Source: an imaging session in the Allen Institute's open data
# One picture takes over the inhibitory cells in a patch of mouse visual cortex

A mouse watched eight photographs, matched for mean brightness and overall contrast, flash one at a time on a screen. They produced a familiar rhythm in the inhibitory neurons of its primary visual cortex (V1), a rise with each flash and a fall in each grey gap. One of them, picture 62, lifted that rhythm onto a plateau. It doubled the population's mean signal and kept the network active through the gaps, when the screen was blank. It held 59% of all the cells at their highest level, while a small group that otherwise followed the flashes especially well fell quiet.

The mouse had a blind spot for a different photograph, picture 77, although its inhibitory cells still signalled that picture's arrival. And when it stopped to drink, nine in ten of those cells quietened. Inhibitory activity here was far from a uniform background. In most cells it depended first on what was on the screen, and second on what the animal was doing.

## The circuit and the experiment

Cortical inhibitory neurons fall into a few families. Broadly, parvalbumin cells restrain the cell bodies of excitatory neurons, somatostatin (SST) cells restrain their dendrites, and VIP cells mainly inhibit other inhibitory cells. VIP and SST cells inhibit each other. Layer 1 holds further types. In this mouse, a five-month-old male, the calcium indicator jGCaMP8s was targeted to all inhibitory families alike, so any family name given to a cell below is a guess.

The recording followed 565 cells for an hour, in eight planes 37 to 325 µm deep, from layer 1 to about the top of layer 4. Activity is given as ΔF/F, the percentage rise in a cell's fluorescence above its baseline. The neuropil, the mesh of inhibitory axons and dendrites between the cell bodies, gave a second and faster signal, rising within about 50 ms of a flash.

The mouse was at the training stage in which natural pictures replace gratings. A picture appeared for 250 ms, followed by 500 ms of grey, and typically repeated about 15 times. Licking when it changed earned water. For 49 minutes the mouse worked, catching 113 of 156 changes (72%) and licking at 17% of comparable repeats. Early licks postponed the change and cut short 71% of its trials. Then it quit, and answered none of the last 60 changes. It walked or ran on its disc for 89% of the hour.

## 1. Picture 62 keeps the network active while the screen is blank

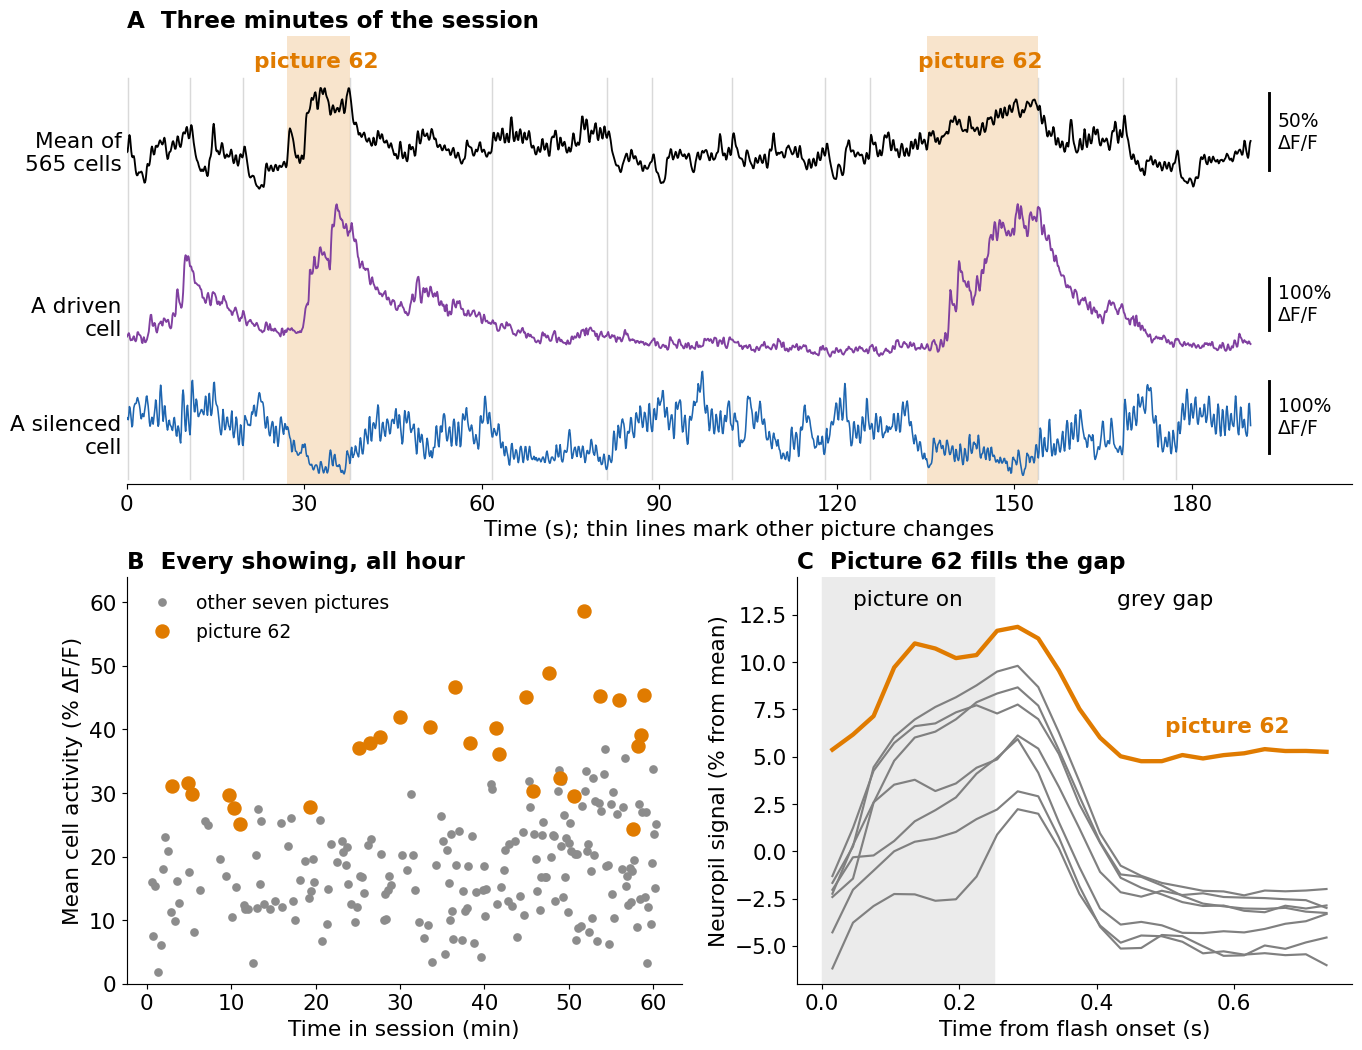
Once a picture had repeated several times, the average cell sat at 37% ΔF/F for picture 62 and at 11–23% for the other seven. Picture 62 gave the highest level in 336 cells. No other picture claimed more than 51. The effect was dependable: all 28 showings of picture 62 exceeded three-quarters of the showings of other pictures (panel B). Running does not explain it, since the mouse averaged 12.2 cm/s during this picture and 12.0 cm/s during the rest. The preference was also present in the cells' raw fluorescence, before any correction for neuropil.

This was a preference in sustained level. The rise with each repeat of picture 62 was among the smallest of the eight, and only 6% of cells gave it their largest flash response.

Much of the extra activity lay between flashes. The neuropil shows this best, because its signal fell to a floor within about 0.2 s of a picture vanishing (panel C). At the peak of the flash, picture 62 beat the runner-up by only 2 percentage points. Late in the gap it beat every other picture by 7 to 11 points. A lingering calcium signal is a poor explanation, because similar peaks should leave similar remains.

The network entered this state quickly. When picture 62 arrived and no reward intervened, the neuropil floor was up by 8.3 points in the very first gap, against 1.5 points for other new pictures. Most of the elevation was gone two flashes after picture 62 left.

So the same grey screen met different levels of inhibitory activity depending on which picture had just been shown. Recurrent or feedback excitation that outlasts the flash could do this. So could release from another source of inhibition, which the next finding makes plausible. Pupil and gaze were not available, and a surge of arousal tied to this one picture remains possible.

## 2. Picture 62 moves two groups of cells in opposite directions

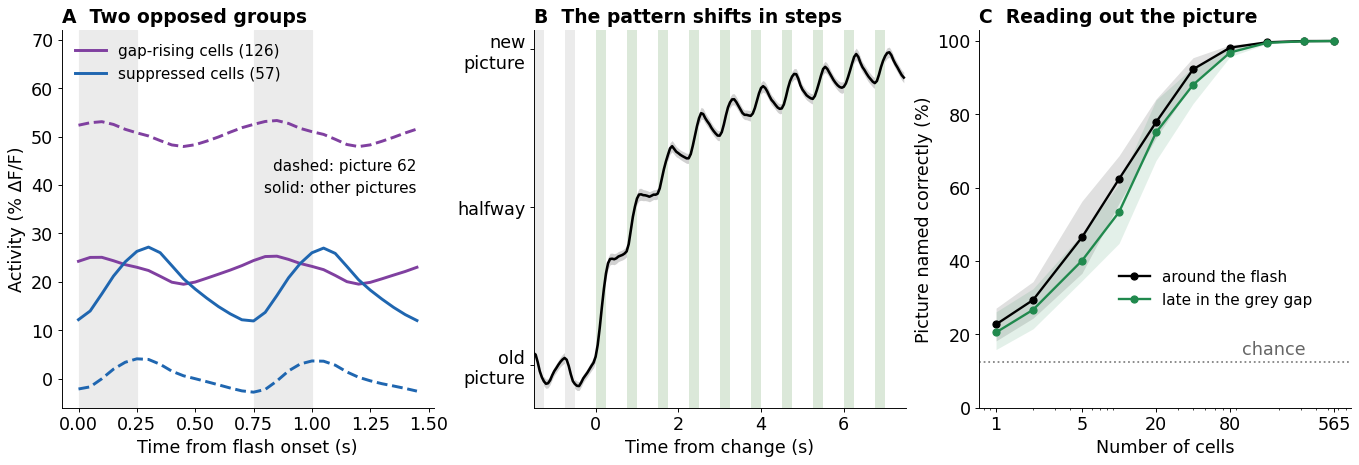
Most cells (74%) rose with each flash. But 126 cells (22%), spread over all depths, climbed during the grey gap and peaked around the start of the next flash. Fading calcium cannot produce a climb, and 94% of these cells showed it in raw fluorescence too. Of these gap-rising cells, 79% preferred picture 62, against 56% of other cells. It lifted the group from 22% to 51% ΔF/F (panel A).

Another 57 cells (10%) were suppressed during picture 62, falling from 21% to 1%. With the other pictures they were strong followers of the flash, giving responses of 14% ΔF/F against 4% in the cells that picture 62 excited. They made up 13% of the cells at 155 µm or deeper and 6% of those above. Their number is uncertain, because the brightening neuropil around them complicates the measurement. Seventeen were significantly dimmed even in raw fluorescence.

Other work suggests who these cells might be. In this task, VIP cells ramp up between flashes of familiar pictures and are suppressed when the picture appears (Garrett et al., 2020, eLife). VIP cells prefer low contrast and SST cells high contrast (Millman et al., 2020, eLife). My guess is that picture 62 has little contrast in the part of the screen that this patch of cortex views. It would then recruit few SST cells, leaving VIP cells and the other targets of SST inhibition free to fire. The photographs were not available to check this.

The 20 seconds of plain grey before the task fit that guess. The gap-rising cells were active then, at 34% ΔF/F, and the suppressed cells were even quieter than during picture 62. That picture may therefore fail to drive them rather than actively inhibit them. Across all cells, though, the grey screen's pattern resembled picture 62's only modestly (correlation 0.27), and picture 61's nearly as much. Nor are the two groups a simple seesaw. While the picture stayed the same, their fluctuations were weakly positively correlated (0.21). That is far below the 0.83 between the gap-rising cells and the remaining population, but it is not opposition.

## 3. Forty inhibitory cells are enough to name the picture

Inhibitory neurons are often described as broadly tuned, yet 562 of the 565 cells distinguished among the pictures. On repeated flashes from held-out stretches of the session, the levels of 10 randomly chosen cells identified the picture 62% of the time. Forty cells reached 92% and 80 cells 98%, against a chance level of 12.5% (panel C above). These levels include calcium built up over earlier flashes. Forty cells scored 73% from the firing inferred within one flash and its gap, and about 35% from the rise at the flash alone. The code was stable. The whole population's patterns from the first half hour identified the pictures without error after the mouse had quit.

Cell bodies carried this information through the gaps. Among clearly tuned cells, the median cell kept 95% of the difference between its best and worst pictures until late in the grey period, when 40 cells still scored 88%. After a change, the population pattern moved toward the new picture in steps (panel B above). It was 27% of the way there on the first flash, 50% on the second and 80% on the fifth. On the first flash, the cells' absolute levels still nearly always named the old picture, while the jump in those levels named the new one 96% of the time.

This looks like a short-term memory, but calcium accumulating in cell bodies would produce the same staircase. The faster neuropil had nearly completed the move by the second flash, and for the seven ordinary pictures it lost about half of its spread between pictures during the gap. I therefore attribute much of the persistence to slow calcium, with picture 62 the best case for continued firing. The selectivity itself may come from each inhibitory cell sampling a biased set of excitatory neighbours.

## 4. The cells report changes that the mouse misses

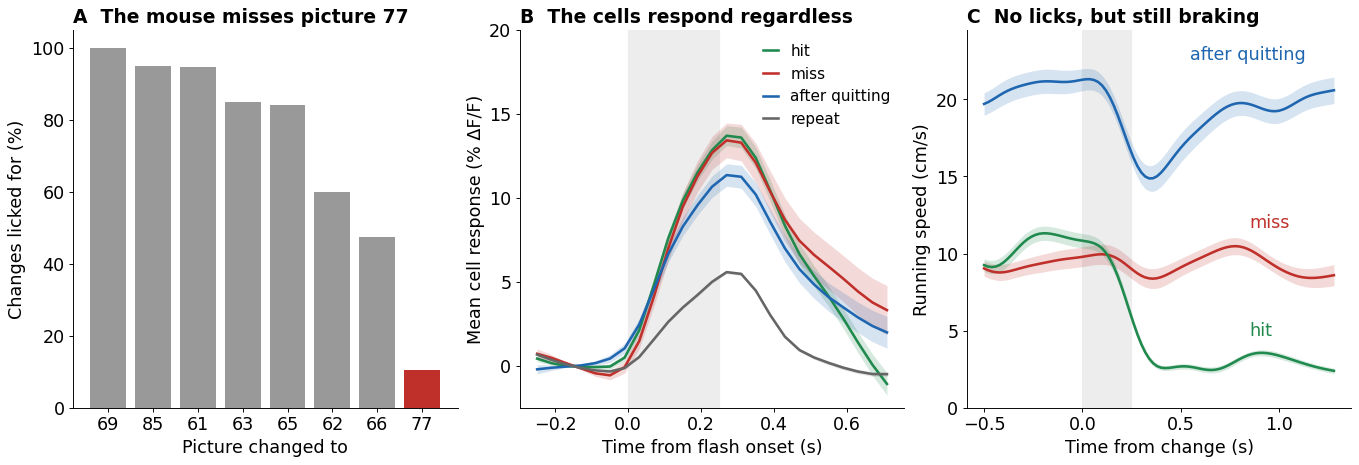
A changed picture evoked 2.5 times the response of the same picture repeated. The enhancement was significant in 83% of cells, and only 1% showed the reverse. The ratio was largest near the surface, where repeats evoked least: 3.4 at 37 µm against about 2 in the two deepest planes, though only 2.6 against 2.1 in raw fluorescence. Most of the extra response was gone by the second flash. Twenty cells separated changes from repeats with a score of 0.83, and all cells with 0.96, on a scale where 0.5 is chance and 1 is perfect. The likely source is input that adapts to a repeated picture. A model with depressing synapses reproduces such adaptation in this task, along with some of the lopsided errors that mice make (Hu et al., 2021, PLoS Computational Biology).

This mouse's errors were very lopsided (panel A). While working, it caught only 2 of 19 changes to picture 77, yet 15 of 19 changes away from it. It caught 90 of 98 changes to its five easiest pictures. Picture 62, for all its effect on the circuit, was middling at 12 of 20.

The inhibitory cells responded either way. Their mean response was 12.2% ΔF/F on hits and 12.0% on misses (panel B). Missed changes to picture 77 were distinguishable from its repeats with a score of 0.95. Picture 77 did have the weakest change signal, 1.8 times its repeat response against about 2 to 4 for the others. Yet pictures near the bottom of that range were caught at least 84% of the time.

The detailed pattern across cells held a hint of the outcome. For a given picture it was more change-like on hits than on misses (score 0.67). This weakened to a non-significant 0.60 within the first quarter second, before most of the movement began. Evidence of the change was thus present in V1 on missed trials. Other circuits may have failed to use it, or picture 77's weaker signal may have fallen short of what they needed.

## 5. After the mouse quits, its cortex and its legs still notice

In the last 11 minutes the mouse ran at about 20 cm/s, more than twice its earlier pace, and licked at little except occasional free drops of water. It had drunk about 1.2 ml and may have been sated. The inhibitory cells carried on. Their response to a change fell only from about 12% to 10% ΔF/F, in proportion with their response to repeats, and changes were still separable from repeats with a score of 0.96.

Unexpectedly, the mouse still braked (panel C above). Within half a second of a change it slowed by 5.6 cm/s, against 0.7 cm/s after a repeat, and then ran on without licking. The blind spot seemed to survive too. Changes to the other seven pictures slowed it by 6.8 cm/s, while the eight changes to picture 77 produced no consistent slowing. Misses during the working period, 35 of 43 of them on the three hardest pictures, were different: the mouse slowed no more than it did for a repeat.

There were therefore two kinds of miss. In the early kind, the change produced no measurable action. In the late kind, it reached the legs but not the tongue. Braking may be a practised first step of the response that outlasts thirst. It is unlikely to be the cause of the cortical signal, which was nearly as clear (0.95) on the 50 changes with little or no braking.

## 6. Drinking quietens nine cells in ten

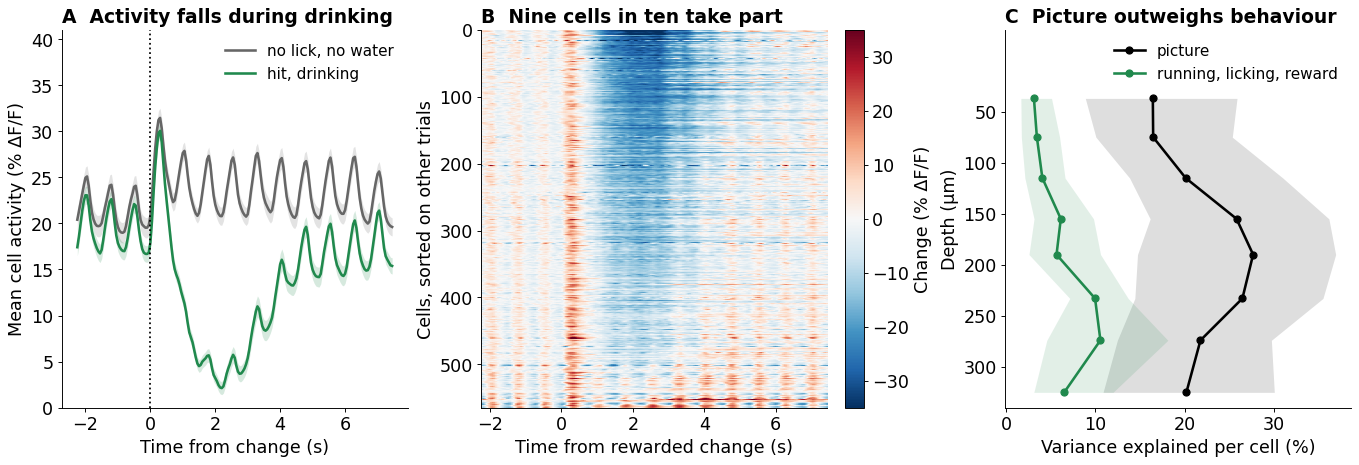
After a hit the mouse nearly stopped and drank, and the population's signal fell from 19% to 4% ΔF/F. It reached its lowest point 2.2 s after the change and had largely recovered by 5 s (panel A). The fall was significant in 509 cells (90%), at every depth, and only seven cells rose (panel B). Responses to the next three flashes shrank to less than half their usual size. Missed changes brought no such fall.

Movement of the brain during licking is an unlikely cause. Nearly every cell dimmed, whereas a shift in focus should brighten some. Total fluorescence also fell by only about 12%, much less than the visual responses did.

Stopping explains part of the effect. In 25 pauses without reward, which were more complete but briefer, activity fell by 4.8 points, against 12.5 points at the same delay during drinking. Flash responses during unrewarded stillness were 59% of normal. Locomotion is known to raise the activity of VIP, SST and parvalbumin cells during visual stimulation (Pakan et al., 2016, eLife), so losing that drive is the likely first ingredient. Drinking appears to add a second, perhaps a drop in arousal or a partial closing of the eyes.

One expected signal was missing. In mice learning an auditory task, reward activates most VIP cells across the cortex (Szadai et al., 2022, eLife). Here, in the second or so after the water arrived, just one cell was significantly more active than after a comparable miss, and 441 were less active. This mouse's rewards may have been too predictable, or the loss of running drive may have masked the signal.

## 7. Moving matters, but moving faster adds little

Almost every cell (97%) was at least slightly more active when the mouse moved than when it stood. Standing usually meant drinking, and without those periods the share was 85%. Twenty cells distinguished drinking from running with a score of 0.94. But the population's activity levelled off at about 5 cm/s. Within running, and for a given picture, higher speed was more often followed by slightly lower activity. Early in the session 91 cells declined significantly with speed and 8 rose. During the fast final period, 120 declined and 15 rose. These effects were small, with median correlations of −0.04 and −0.10, and nearly vanished when speed and activity were compared at the same moment. Mean activity was higher late in the hour, but it did not step up when the mouse quit, and slow drift in brightness clouds that comparison. Locomotion seems to act on this circuit mostly as a switch, as might be expected of a neuromodulatory input that saturates at a walk.

Behaviour mattered more in the deeper planes (panel C above), although the brighter cells there may exaggerate the trend. Running, licking and reward together accounted for 3% of the median cell's variance at 37 µm, 11% at 274 µm and 6% at 325 µm. Picture identity accounted for 21% overall and outweighed behaviour in 85% of cells. In a mouse that rested more, the balance might differ.

## 8. A few cells go their own way

The typical cell tracked the population mean with a correlation of 0.51. Only 19 ran against it, 17 of them from the group suppressed during picture 62, and just four did so in raw fluorescence. Two stood out, at 155 and 190 µm, with correlations of −0.29 and −0.45 that stayed negative in raw fluorescence. Both gave large flash responses of about 30% ΔF/F, and both dropped to baseline during picture 62. Both were also among the seven cells that rose during drinking, by 13 and 18 points, although in raw fluorescence they barely brightened while their surroundings dimmed. The deeper one is the blue trace in the first figure. They behave as if held down by the other inhibitory cells and released whenever those fall quiet.

Their opposite was a cell at 115 µm, the purple trace in the same figure. It barely registered single flashes, but swelled to nearly 200% ΔF/F during picture 62, against 26–50% for the other pictures. Afterwards it took 4.3 s to fall halfway back, compared with 1.1 s for the excited cells as a group. Either it keeps firing long after its input ends or it clears calcium unusually slowly.

## What this session leaves open

These results describe one patch of cortex in one mouse on one day. Excitatory cells were not recorded, so more activity in inhibitory cells need not mean more inhibition of the cortex's output. The main guess is testable, however. If the cells are later typed by their gene expression, those suppressed during picture 62 should be mostly SST cells and those that climb through the gaps mostly VIP cells. A patch of V1 that views a different part of the screen might well be taken over by a different picture.

